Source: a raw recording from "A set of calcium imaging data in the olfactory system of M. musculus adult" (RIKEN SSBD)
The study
In vivo two-photon GCaMP imaging at several stages of the adult mouse olfactory system, comparing activity during nasal airflow (natural breathing, artificial sniffing or continuous flow) and during odors at several dilutions. This is one recording of many and may be uneventful.

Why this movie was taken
It is an odor trial, amyl acetate 1:2000 (inferred from the file label), in a living mouse. The field is olfactory bulb glomeruli, with signal inferred to be from mitral/tufted cell dendrites; GCaMP variant and genotype are not recorded. Artificial sniffing is inferred at one cycle per 0.6 s. Stimulus times are not recorded; onset at about 43 s is inferred from other trials of the series, and the end is unknown. Both panels show the same narrow strip, 509 x 24 µm, 0.66 µm per displayed pixel. Top: gray fluorescence, fixed contrast, lightly smoothed. Bottom: dF/F against the mean of 36-41 s, blurred by 4 µm: black no change, red +30%, yellow +80%, white +150% or more, blue -25%, cyan -50%. 264 frames, 0.106 s apart, each the mean of 3 scans, cover 36.0 to 63.9 s of a 70 s recording. Motion and bleaching are not corrected, so either can appear as dF/F changes.

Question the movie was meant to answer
Does fluorescence in the strip change during the odor trial, and if so where, when, in which direction, and with what relation to the sniff cycle?

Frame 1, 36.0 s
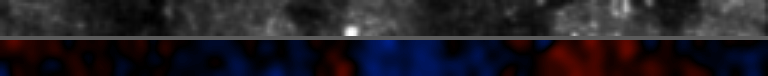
Mitral and tufted cells, the output neurons of the olfactory bulb, appear to be the source of the signal here, through the dendritic tufts they send into glomeruli. In each glomerulus, axons from sensory neurons sharing one odorant receptor release glutamate onto the tufts, while local interneurons restrain both the axon terminals and the tufts. Spikes and synaptic input let calcium into the tufts, and GCaMP reports it with a lag. Airflow alone can drive this circuit, because many sensory neurons also respond to mechanical force, so artificial sniffing may impose a rhythm before any odor arrives. The trial asks how amyl acetate changes that activity and which glomeruli it recruits or suppresses.

The bulb is now in its pre-odor state, about 7 s before the inferred onset. Several patches of brighter, mottled neuropil, probably glomeruli, are separated by dimmer gaps. One compact bright spot could be a juxtaglomerular cell body or a thick dendrite. Activity is not uniform: the patch beside that spot sits modestly below its own baseline mean, while another farther along sits modestly above. Those patches may be at different phases of the sniff cycle or fluctuating spontaneously, but tissue motion could also contribute, and one frame cannot separate these.

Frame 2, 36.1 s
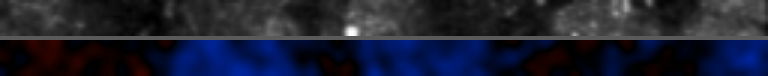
Calcium reported by GCaMP falls in several glomerular patches within about 0.1 s, still well before the inferred odor onset. The patch on the near side of the compact bright spot slips from roughly its own mean to modestly below it. The farther patch that had been above its mean returns close to baseline, and the one at the far end dips further. The neuropil beside the spot stays low, and the opposite end barely changes, so this is not a uniform dimming of the strip.

One reading is that mitral and tufted tufts are between bouts of airflow-driven input, with calcium being cleared after the last one, perhaps at somewhat different phases in different glomeruli. The bright spot and mottled neuropil hold their positions, arguing against a large sideways shift, but slight movement in depth or noise could produce a similar drop. Recurrence every 0.6 s would support a sniff-locked rhythm; one step cannot.

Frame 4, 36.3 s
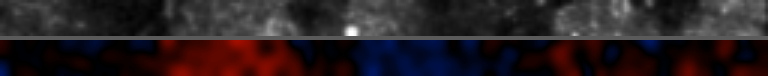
Calcium surges in one glomerulus while its neighbour stays low, which looks like a burst of input to one set of mitral and tufted tufts. The patch on the near side of the bright spot climbs from about a tenth below its mean, through baseline, to roughly 12% above it within 0.2 s, with most of the rise in the second half. It brightens across its width and stops at the dim gap before the spot. The two farther patches recover to baseline or slightly above, whereas the neuropil just beyond the spot remains modestly depressed.

With odor still about 7 s away by the inferred timing, airflow-driven sensory input is a plausible cause. The lagging glomerulus may receive later input or stronger local inhibition. The tissue pattern holds its place, and opposite signs in neighbours make a uniform depth shift unlikely, though uneven movement remains possible. One rise cannot yet establish sniff locking.

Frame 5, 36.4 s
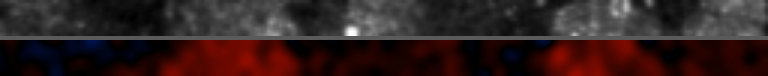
Calcium now rises in a second glomerulus while the first holds its gain, so the surge is spreading across the bulb with staggered timing. The patch on the near side of the bright spot stays about 12% above its mean, having done most of its climbing one frame earlier. The first large patch beyond the spot now reaches a similar level from near baseline. The neuropil just beside the spot crosses from below its mean to slightly above, while the patch at the opposite end remains near or slightly below its own.

This favours later input over sustained inhibition for the lagging tufts, though release from inhibition could also lift them. A single bout of airflow could produce such offsets if sensory axons and local interneurons engage each glomerulus at different latencies, but the 0.1 s sampling and GCaMP's lag leave the true delay uncertain. The main landmarks stay put, although slight depth movement could contribute to the shared rise.

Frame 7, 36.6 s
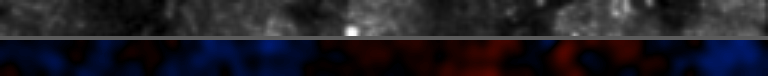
The surge now ends in the same order it began. The glomerulus on the near side of the bright spot slips to about half its gain, then drops to roughly 4% below its mean within the last 0.1 s. The large glomerulus beyond the spot, which rose later, holds its level one frame longer and then falls to patchy values around or slightly above baseline. The far-end patch sinks about 8% below its mean, while the neuropil beside the spot and the dim gap beyond it stay mildly raised.

Input to the tufts has probably paused, perhaps with local inhibition helping, so calcium is cleared. Values below the mean need not signal active suppression, since that mean averages peaks and troughs. The near glomerulus was last low about 0.5 s ago, compatible with a 0.6 s sniff rhythm but only one cycle. The final drop is fast for GCaMP decay, so slight depth movement may add to it.

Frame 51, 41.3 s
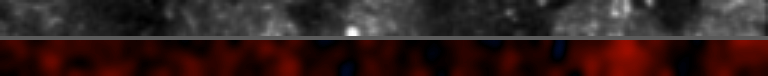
The glomeruli keep cycling through small calcium rises and falls without drifting to a new level, so the bulb still looks like its pre-odor self, about 2 s before the inferred onset. The shift from mostly below-mean patches to mostly above-mean ones is a change of phase: in the latest cycle the glomerulus before the bright spot falls about 12% below its mean, rebounds to 12% above it within 0.3 s, and is already fading. The far-end glomerulus rises and peaks almost with it, while the large glomerulus beyond the dim gap lags by a fraction of a frame and is now at its peak. The neuropil beside the spot lags most, peaking while the others were falling. It also wanders slowly, from about -13% at 39.8 s to +12% at 40.9 s, so its excitability or input varies without odor.

The order repeats every 0.60 s throughout this interval, which strongly supports sniff locking. Airflow probably excites sensory axons each cycle, with input latency and local inhibition setting each glomerulus's phase. Landmarks hold still and neighbours differ in timing, so uniform movement explains this poorly, though rhythmic uneven movement could add to it.

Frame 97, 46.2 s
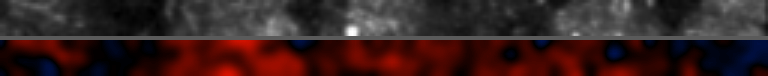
Mitral and tufted tufts in the large glomerulus beyond the dim gap give one brief, strong calcium burst close to the inferred odor onset, while the glomerulus before the bright spot gains a weaker, longer-lasting lift. The burst starts at about 43.5 s, as a sniff-locked rise begins, peaks near 84% above the mean at 43.7 s, stalls in its fall on the next sniff and is down to about 8% by 44.6 s. The glomerulus before the spot jumps to 22% at the same moment, then cycles on a raised floor, between about 8% and 36% near 44.8 s and 3% and 29% around 46.2 s. Its swing grows only slightly, so standing calcium is added beneath the airflow rhythm. The neuropil beside the spot sits 10-17% low during the burst, but it began sinking before it; the far end only cycles.

Amyl acetate probably excites sensory neurons of two receptor types. Adaptation of their input could end the burst, as glutamate input to these dendrites often adapts over repeated odor sniffs (PMC8059884). A change in airflow at odor delivery is the main rival, since the large glomerulus also bursts when airflow alone is raised. The tissue shift is too small for changes that fill one glomerulus and stop at its edges.

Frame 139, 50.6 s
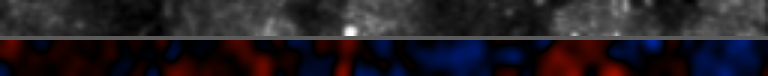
The glomerulus before the bright spot has lost most of its sustained calcium gain but kept its sniff rhythm. About 7 s after the inferred odor onset, its mitral and tufted tufts again fall about 7% below their mean before rebounding to about 17% above it, whereas at 46.2 s even the trough stayed above baseline. Its cycle average has sunk steadily to about 5%, with the swing near 25% throughout. Sensory neuron adaptation, growing local inhibition or the end of the odor could each withdraw the extra drive while airflow input continues; without a known offset these cannot be separated.

The large glomerulus beyond the wide dim gap, back near baseline after its burst, now pulses to about 24% at its strongest and returns close to baseline between sniffs. Its cycle average has crept up from about 2% to 10%, a modest second gain that could be renewed recruitment. The dim gap is only a few percent low and rises and falls with the neuropil beside the spot, so both may belong to one glomerulus or share its out-of-focus signal; the dip needs no separate inhibition. A slight tissue shift persists, leaving a fixed gain along the bright spot's edge, so the smaller changes remain uncertain.

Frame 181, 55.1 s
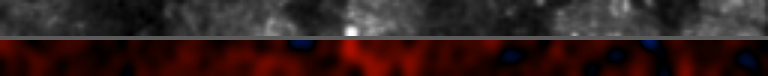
Calcium in the neuropil beside the bright spot, possibly a separate glomerulus, has risen modestly and its sniff pulse has grown. From about 51 s to 55 s, some 8-12 s after the inferred odor onset, its mitral and tufted tufts peak about 15-17% above their mean and fall close to baseline between most sniffs, against roughly -5% to 10% around 50 s. The cycle average is up by several percent, so the tufts gain some standing calcium as well as a larger pulse. Each pulse still follows that of the glomerulus before the spot by about 0.1 s. That glomerulus keeps its swing, from about 8% below to 17% above.

The large glomerulus beyond the dim gap has let its second gain lapse: after a last 23% peak at 50.8 s it peaks near 15% at most and dips below its mean, which weakens the case for sustained recruitment. The gap rises with the neuropil beside the spot, so steady bleaching cannot alone explain its earlier dip.

Late odor recruitment, release from inhibition or slow spontaneous change could lift the neuropil, and the rise is only slightly larger than its pre-odor wandering. A fixed tissue shift would not cycle back toward baseline, though rhythmic movement could contribute.

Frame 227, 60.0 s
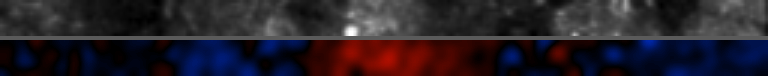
The large glomerulus beyond the dim gap drops abruptly below baseline, then largely recovers. Starting at 55.2 s, about 12 s after the inferred odor onset, its mitral and tufted tufts average some 14% below their mean for nearly 3 s, with troughs near 20% and a smaller sniff ripple. They recover in steps between 58 and 59.2 s. The change fills this glomerulus, while the one before the spot sinks only slightly, cycling between about -15% and 7-10%. The far end also drifts a few percent low, as bleaching or slow movement might cause.

The neuropil beside the spot behaves differently: it skips a clear pulse around 55.6 s, then peaks at 17-20% at 56.2, 58.2 and 59.8 s, keeping a raised average. That difference argues against a uniform depth shift.

The drop may mark the end of the stimulus. In the same field with raised airflow, the large glomerulus also sinks, at about 56 s. Loss of sensory drive could lower it, or interneurons could suppress it: some juxtaglomerular neurons respond when an odor stops (PMC3578271). The odor end is not recorded, so this stays a guess. The raised neuropil cannot be assigned to amyl acetate, since it also stays high late in the airflow recording.

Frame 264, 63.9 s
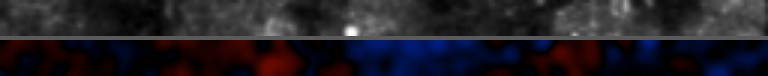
Calcium in the neuropil beside the bright spot waxes and wanes slowly while airflow still paces the bulb. About 18 s after the inferred odor onset its mitral and tufted tufts sink until their peaks reach only a few percent and their troughs about 6% below the mean (60.8-61.4 s). They recover to peaks of 13-14% at 62.2-62.9 s, then fall to about 10% below the mean by 63.8 s. The glomerulus before the spot holds its range and its lead, dropping some 15% and rebounding to about 4-8% above its mean in each cycle. The large glomerulus beyond the dim gap is back to pulsing around baseline, with one stronger peak of 13% at 62.3 s, and the far end remains a few percent low.

The neuropil's late gain therefore did not simply fade with an odor; the return and second fall look more like slow changes in input, inhibition or excitability, resembling its wandering before the odor. Bleaching cannot produce the recovery, and the adjacent glomerulus keeps its swing, though slight movement could contribute. Without a known odor end the cause stays open.

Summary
Sensory axons drive mitral and tufted tufts within glomeruli, while local interneurons limit that drive; GCaMP reports the resulting calcium. Before the inferred odor, glomeruli pulsed every 0.60 s at staggered phases: the one before the bright spot and the far-end one first, the large one beyond the dim gap about 0.06 s later, and the neuropil beside the spot about 0.1 s later. Airflow probably paced this.

At 43.5 s, on the rising phase of a sniff, the large glomerulus burst to about +84% and was back near +8% by 44.6 s. The glomerulus before the spot rose with it, and its cycle average stayed about 20% up near 45 s before decaying to 5% by 50 s. The neuropil beside the spot was 10-17% low during the burst, in a dip that began earlier. The large glomerulus had a small second gain at 48-51 s, then dropped to about -14% on average from 55.2 s, recovering by 59.2 s. The neuropil beside the spot rose modestly from 51 s, to peaks of 15-20%, and then waxed and waned.

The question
Yes, fluorescence changes, differently in different places. The large glomerulus brightens at 43.5-44.5 s, across about two sniffs, and dims at 55.2-59 s. The glomerulus before the spot carries a raised floor from 43.5 s that mostly decays by 50 s. The far end shows no clear response. The sniff rhythm precedes and outlasts all of this with its order unchanged.

The timing fits amyl acetate, but a second recording of the same field, with increased airflow, shows that odor is not required: the large glomerulus bursts there too, to about +71% from 43.5 s, and dims from about 56 s. That response is longer and broader, also reaching the far end (+65%) and the neuropil beside the spot (+35%), neither of which is excited here. The narrow pattern therefore favours an odor response, probable but not proven, since an airflow change at odor delivery could contribute. The late rise beside the spot also occurs in the airflow recording, so it is not evidence for odor. Stimulus and sniff times are unrecorded. Motion is uncorrected, but the measured lateral shift is only a fraction of a micrometre; depth movement cannot be excluded.

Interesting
1. The large glomerulus responds to both the odor trial and raised airflow, but more briefly here. Its sensory neurons may be both odor-responsive and mechanosensitive, with adaptation or presynaptic inhibition ending the odor burst sooner. Moderate confidence in a neural response, low in the mechanism; compare blank valve switches, an odor dilution series and recordings from sensory axons.

2. In the glomerulus before the spot, calcium shifts upward while its swing stays near 25%. Odor may add a steady drive to the airflow rhythm rather than amplify it, although slow GCaMP clearance or saturation could flatten the swing. Moderate confidence in the additive pattern; image faster and record voltage or glutamate.

3. The glomerulus that burst most strongly is the one that later drops, at a time when excited glomeruli also drop in the airflow recording. The end of the stimulus could withdraw drive or recruit interneurons that respond at odor offset (PMC3578271). Low confidence; vary stimulus duration, record its times, check focus and silence local interneurons.

